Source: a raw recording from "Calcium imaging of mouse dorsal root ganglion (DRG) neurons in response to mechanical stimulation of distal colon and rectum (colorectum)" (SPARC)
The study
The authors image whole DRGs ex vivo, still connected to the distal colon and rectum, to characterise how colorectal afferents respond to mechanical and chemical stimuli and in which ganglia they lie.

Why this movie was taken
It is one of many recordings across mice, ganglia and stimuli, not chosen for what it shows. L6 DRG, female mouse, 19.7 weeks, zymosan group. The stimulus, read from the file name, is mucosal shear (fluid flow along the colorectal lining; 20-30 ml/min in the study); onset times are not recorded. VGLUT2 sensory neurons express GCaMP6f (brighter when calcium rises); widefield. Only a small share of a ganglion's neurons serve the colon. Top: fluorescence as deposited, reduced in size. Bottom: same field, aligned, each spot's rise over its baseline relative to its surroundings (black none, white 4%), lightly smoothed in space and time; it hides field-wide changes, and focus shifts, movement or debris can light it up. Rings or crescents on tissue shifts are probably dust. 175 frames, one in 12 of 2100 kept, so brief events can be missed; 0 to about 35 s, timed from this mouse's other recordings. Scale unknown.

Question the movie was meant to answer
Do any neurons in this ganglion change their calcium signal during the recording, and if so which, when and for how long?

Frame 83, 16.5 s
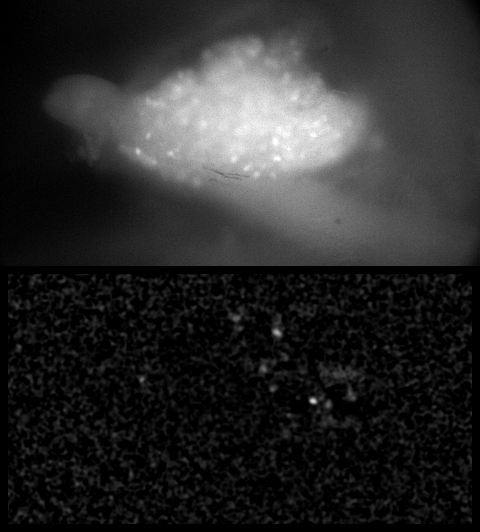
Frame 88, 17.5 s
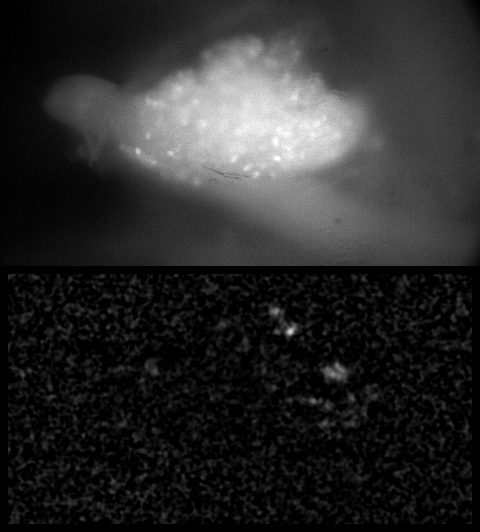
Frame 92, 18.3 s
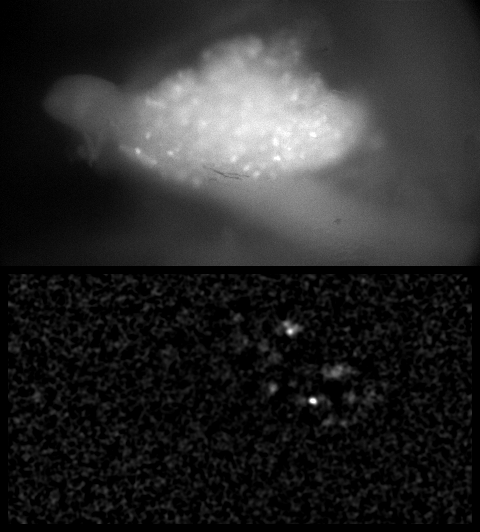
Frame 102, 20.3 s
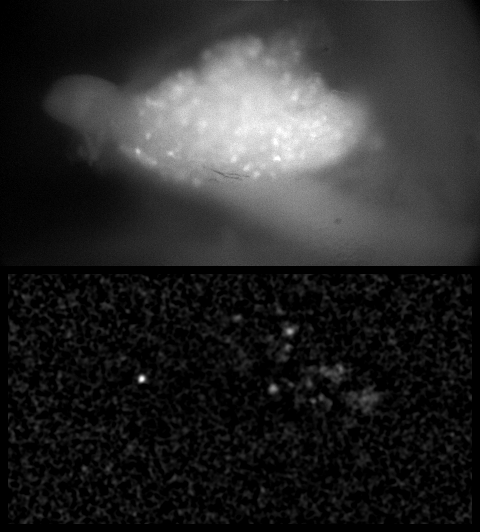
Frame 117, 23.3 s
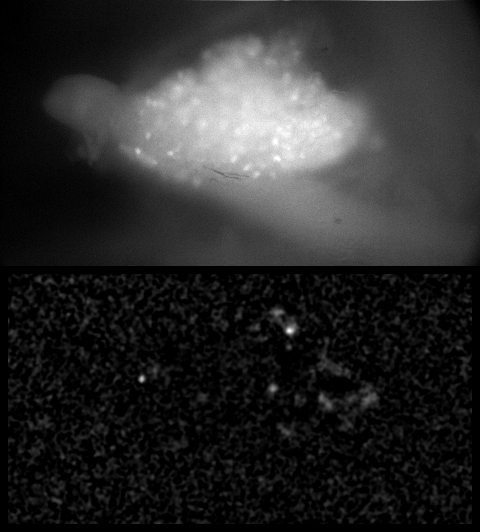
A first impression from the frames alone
Stump-end neuron fires in a quasi-regular series of bouts, about 2-3 s apart, starting several seconds after probable onset. Seen: this compact soma is raised near 14.5 (weak), 16.8, 20, 22-23, 25, 27.8 (weak), 30.4 and 32.0 s, then silent. Gaps are about 1.6-3.2 s, and the strongest bouts come in the middle and late part. The notes list the bouts but do not treat them as a rhythm. Inference: either a slow intrinsic burst cycle (calcium- or sodium-dependent afterhyperpolarisation ending each burst) or endings driven by rhythmic colorectal contractions that flow evokes after a delay. The second would make this an indirect, contraction-driven response, which the background does not mention.

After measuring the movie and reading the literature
Repeated flickering of one gut-ganglion neuron, rhythm unproven
One small neuron in a mouse sensory ganglion connected to the bowel brightens again and again during a fluid-flow recording, but its flashes are not shown to be rhythmic, it is active before flow seems to start, and the 2-3 second series is absent from all three other recordings of the same cell.

The tests that would settle the cause could not be run: gut-wall motion and pressure were not recorded, stimulus times are missing, there is no stimulus-free run, and only one frame in twelve is available. What follows concerns one neuron in four recordings of one ganglion.

The neuron's activity is real. A compact soma brightens by up to 6-7% relative to its surround in the deposited fluorescence, beyond the 99th percentile of control sites and independent of alignment. The reader's times hold to about 0.3 s. Two parts of the description change: an event at 1.4 s was missed, and several later bouts are ripples on plateaus lasting about 5 s.

The rhythm is not established. It appears in 1 of 4 recordings of this cell. The seven late intervals, 1.8 to 3.4 s, look tidy, and they sit at or below the 5th percentile of a plain refractory process. But an indicator lasting about 1.3 s per spike, plus smoothing and peak detection, spaces random firing evenly too: with these included, p is 0.04-0.10 at the loosest threshold and about 0.6 at the next. At a looser setting even noise peaks in the quiet phase have the same spacing, and the autocorrelation has no side peak. The test has little power, so a loose rhythm is not excluded.

The same soma is active in the other three recordings, with uneven peaks, and these are separate runs. Activity before the probable onset clears the control 99th percentile in 3 of 4 runs. Against calling it ongoing, the early peak falls at 1.4-1.6 s in 3 of 4, so recording start may evoke it. I favour irregular low-rate firing, partly ongoing and partly stimulus-related, at about 70%. Whether zymosan matters is untested.

In 2 of 2 flow runs the cell becomes active about 5 s after a field-wide step that probably marks flow onset, and the slow envelopes correlate (r=0.39, p=0.018). The bouts do not align (p=0.11), other cells correlate similarly, and the quiet began before the step. Contraction as the cause is untested: motion shows no link, and brightness is borderline.

The nearest paper, PMC7991386, reports shear-evoked firing below 2 Hz in this preparation; its Figure 6 could not be seen. Spontaneous DRG activity is also in print (PMC11017743). Nothing is left as established and new: a good signal, an unproven rhythm, and mechanisms this movie cannot separate.

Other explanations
1. Colorectal contractions drive the bouts: about 17%, untested directly. For: pelvic muscular-mucosal afferents respond to contraction (PMC6288476); the late envelope in both shear runs would fit. Against: cell versus ganglion motion or brightness is within or at chance (max |r| 0.28, 0.43, 0.49; null 95% 0.67, 0.63, 0.48; brightness is just above, without correction for three signals). Motion noise (0.03-0.05 px) would hide weak coupling. Other active sites mostly do not share the bouts (zero-lag r <=0.35), although the highest, 0.30-0.35 at about five sites, were not tested for chance. Colonic submucosal pacemaker cells run at about 15 per minute, 4 s apart (PMC7806270).
2. Intrinsic burst cycle: about 8%, untested. For: the loosest-threshold CV and the plain refractory comparison. Against: no autocorrelation peak; 0 of 3 other runs. A scan of six movies found 27 sites with >=6 peaks; CVs among those printed run from 0.24 to 1.04, so a few sites look as even as this cell (not checked against noise).
3. Movement, focus or dust: about 3%. Against: compact soma, stable ring, same trace with and without alignment.
4. Pulsing of flow: about 2%. The rig uses hydrostatic columns and valves.

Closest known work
NEAREST: PMC7991386 (opened): same lab, preparation, indicator and stimuli; low-rate (<2 Hz) shear-evoked transients. What differs: it does not analyse intervals, regularity, delay or pre-stimulus activity. What is left as new: nothing established; only an unproven rhythm and a two-run delay.
PMC6513768 (opened, Results and part of Discussion): same preparation, Fig 3C caption indicates a shear response; threshold stimuli give a few spikes over seconds. No rhythm or delay in the parts read.
PMC11017743 (opened by keyword): spontaneous transients in mouse L4 DRG in inflammatory pain, silenced by lidocaine; somatic, in vivo, GCaMP6s.
PMC3791392 (opened by keyword): maintained stretch-activated discharge of mouse rectal afferent endings persists in nifedipine; stretch, endings rather than somata.
PMC5739434 (opened by keyword): rat bladder L6 root fibres fire with transient contractions; different organ.
PMC6288476 (opened by keyword): review of colorectal afferent classes and contraction sensitivity.
PMC7806270 (opened by keyword): colonic pacemaker cells about 15 per minute.
PMC3081829 (abstract only): ectopic activity in injured DRG neurons, a lead for the intrinsic rival.

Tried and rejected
Artefact: rejected. Rhythm (interval CV, autocorrelation, spectrum, Poisson+kernel and phase-randomised nulls): not established and not excluded. Phase-locking to motion or brightness: not shown (brightness borderline). Shared bouts with other cells: not found. Lyr1 and Lyr2 as simultaneous focal planes, as the rig allows: rejected, since seven matched sites correlate at only -0.14 to 0.58 at zero or 2.4 s lag. Lock to distension steps: mixed; in Lyr1 distension the cell peaks within two population steps, in Lyr2 distension it rises before the steps and is quiet in the last.
PROCESSING: alignment, local background and contrast did not create the activity, since it is in the unaligned deposited panel. Bottom-panel clipping at zero exaggerates the silence between bouts. Temporal smoothing, indicator decay and peak detection can produce the apparent even spacing. Keeping 1 frame in 12 (0.2 s) hides single spikes and can merge or miss brief ones, but does not make humps of 1-2 s.

